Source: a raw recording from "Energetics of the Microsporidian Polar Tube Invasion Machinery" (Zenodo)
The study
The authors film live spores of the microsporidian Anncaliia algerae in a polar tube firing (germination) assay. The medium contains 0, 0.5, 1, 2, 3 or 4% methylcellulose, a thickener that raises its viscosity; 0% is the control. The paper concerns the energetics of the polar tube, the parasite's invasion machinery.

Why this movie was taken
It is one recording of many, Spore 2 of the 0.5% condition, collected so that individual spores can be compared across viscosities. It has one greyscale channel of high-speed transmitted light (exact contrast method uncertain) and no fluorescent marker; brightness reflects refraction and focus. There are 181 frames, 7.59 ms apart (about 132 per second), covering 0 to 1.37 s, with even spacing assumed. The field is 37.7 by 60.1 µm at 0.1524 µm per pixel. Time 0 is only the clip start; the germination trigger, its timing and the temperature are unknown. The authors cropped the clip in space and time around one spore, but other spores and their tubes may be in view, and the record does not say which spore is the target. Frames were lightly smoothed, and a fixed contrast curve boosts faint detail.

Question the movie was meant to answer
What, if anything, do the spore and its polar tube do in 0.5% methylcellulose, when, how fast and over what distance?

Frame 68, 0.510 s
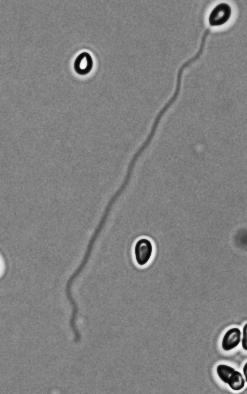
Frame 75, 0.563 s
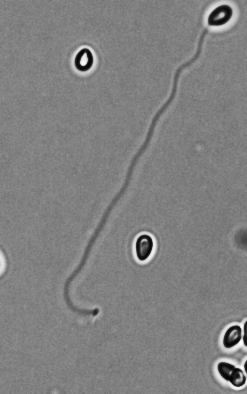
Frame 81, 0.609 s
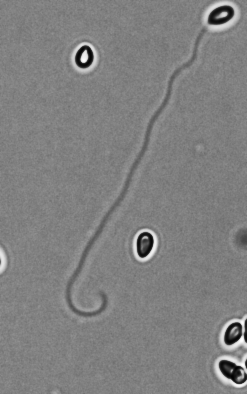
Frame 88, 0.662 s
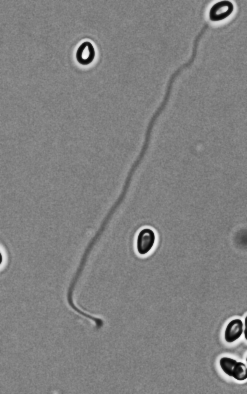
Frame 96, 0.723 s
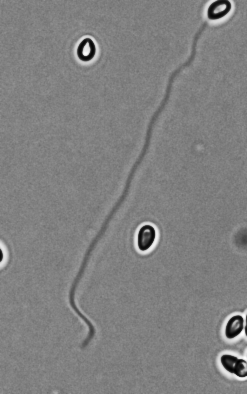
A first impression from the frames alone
A long plateau ends in abrupt emptying, as if an outlet or plug had opened. Seen: fast growth stalls near 0.495 s, the tube then creeps only a few micrometres, and a body appears at the tip at 1.233 s. The shaft's loss of contrast then crosses most of the tube in about 20 ms, very roughly 1 mm/s. A static phase before cargo emergence is known from other work. What stands out is the contrast between about 0.74 s of waiting and about 20 ms of emptying. Inference: the delay may be set by a gate (a closed tip, jammed nuclei, or a pressure threshold) and not by steady transit. A pale spore before release suggests much cargo had already left it.

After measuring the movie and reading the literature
Polar tube waits, then releases cargo abruptly
After shooting out its tube, the spore waits about 0.7 seconds before a cargo droplet pops out of the tip and the tube fades within about 75 ms, a wait-then-expel pattern that the authors had already described.

The decisive test of the 'gate' idea, seeing the cargo or the tip opening, cannot be run on these unlabelled movies; the cause of the wait is untested.

What is seen is ordinary germination. The tube grows at about 105 um/s until it slows sharply near 0.49 s. For the next 0.74 s it is nearly still but not completely: after the end curls and uncurls, length creeps from about 57 to 62 um, almost stopping over frames 131-158. At frame 163, 1.230 s, a small dark body sits at the tip where the frame before shows none.

The emptying is slower than the first reader said. Shaft contrast falls from 90% to 10% in about 53 ms and is gone in about 75 ms, nearly at once along 50 um, so a front at 1 mm/s cannot be supported. The midpoint is about 40 ms after the body appears, although the decline starts at about that moment. The body swells from about 1.3 to 2.2 um, and the spore is pulled about 6 um towards the tip while its neighbours drift the other way. Those neighbours also change focus, so this clip alone leaves doubt; in the 4% clip the surroundings look unchanged by eye while the tube fades and straightens.

Wait, body and fade occur in four of six clips including this one. In the other two no cargo leaves before the clip ends. The fade is not always fast: about 70 ms in the 0% clip, irregular in 0.5% Spore 1 and about 200 ms in the 4% clip. That counts against a general abrupt emptying.

A plug remains possible, but so do a pressure threshold and a slowing eversion. In the 0% clip the tip creeps on until release. The pale spore proves nothing, because it pales while rotating.

The authors' group had already reported the biology. Their 2020 paper gives a static phase of 790 +/- 360 ms in this species, nuclei that pause in all seven recordings, failed releases and slight shortening. The source paper describes nuclei that pause and are 'abruptly expelled', and proposes threshold triggers, chiefly buckling of the spore wall; its predicted times, 0.36-0.70 s, are earlier than the roughly 1.1 s here. Captions for Figures 1E and 5A-B indicate the same phases. Cryo-tomography in another species shows wider filled and narrower empty tubes, which suits the fade.

What I did not find in print is the timing of the shaft fade after the body. It varies among four clips, rests on by-eye onsets, and is at most a small refinement.

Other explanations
1. Closed tip or plug that suddenly opens (the reader's gate), about 20%. For: the body appears between two frames. Against: no opening seen; in the 0% clip the tip keeps creeping in a zigzag until release; the fade takes 200 ms in the 4% clip.
2. Slow completion of eversion, with release when the last tube everts, about 20%. For: decelerating creep in the main and 0% clips. Against: only about 0.2 um added over frames 131-158 of the main clip.
3. Steady slow cargo transit, about 10%. Unlabelled contents are invisible here, but published labelled nuclei pause in all seven recordings of this species.
4. Focus or rotation as the whole cause of the fade, about 5%. For: free spores change focus at the same time in the main clip. Against: surroundings that look stationary and unchanged in the 4% and 0% clips (by eye, not measured).
Percentages 1-3 are for the trigger and are judgement; rival 4 is separate.

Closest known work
Nearest: PMC10942582 (opened): same species and dataset; two-stage wait and abrupt expulsion plus a pressure-threshold explanation. Differs: nuclei labelled; no shaft-contrast measure found.
PMC7526891 (opened): same species; three phases, static phase 790 +/- 360 ms (our 0.74 s is typical), nuclei pause in all seven recordings and move at about 270 um/s, tube shortens 3%, some events never release cargo (compare our 2 of 5). Differs: no shaft-fade timing found.
PMC10931468 (opened): Vairimorpha necatrix; triphasic firing, shortening after emergence, cargo-filled tubes over 120 nm and empty tubes under 120 nm by cryo-tomography. Differs: static snapshots, other species.
PMC10229552, PMC5413088, PMC10865828: search results only, not opened.
Left as new: only the time course of the shaft fade relative to the body.

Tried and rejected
Travelling-wave speed: unresolved in the main clip (half-time spread 12 ms over 50 um). First fixed-path traces in other movies were misplaced by the sheet header and replaced. Length in frames 70-95 discarded (tracing short cuts). Spore brightness as cargo content rejected (rotation and focus). Body volume as a cargo budget not used. The 0.5% Spore 1 path covers only 18 um of distal tube, and one segment is noisy. Not run: neighbour-intensity controls in the 4% clip, traced lengths in other clips, fade measurement in the two clips without release. Processing: no projection or averaging over time is involved; the nonlinear contrast curve and single focal plane can shift fade percentages and timing by some frames and distort body size, but cannot make the body or the recoil. The authors' cropping hides what follows in the 2 non-releasing clips.

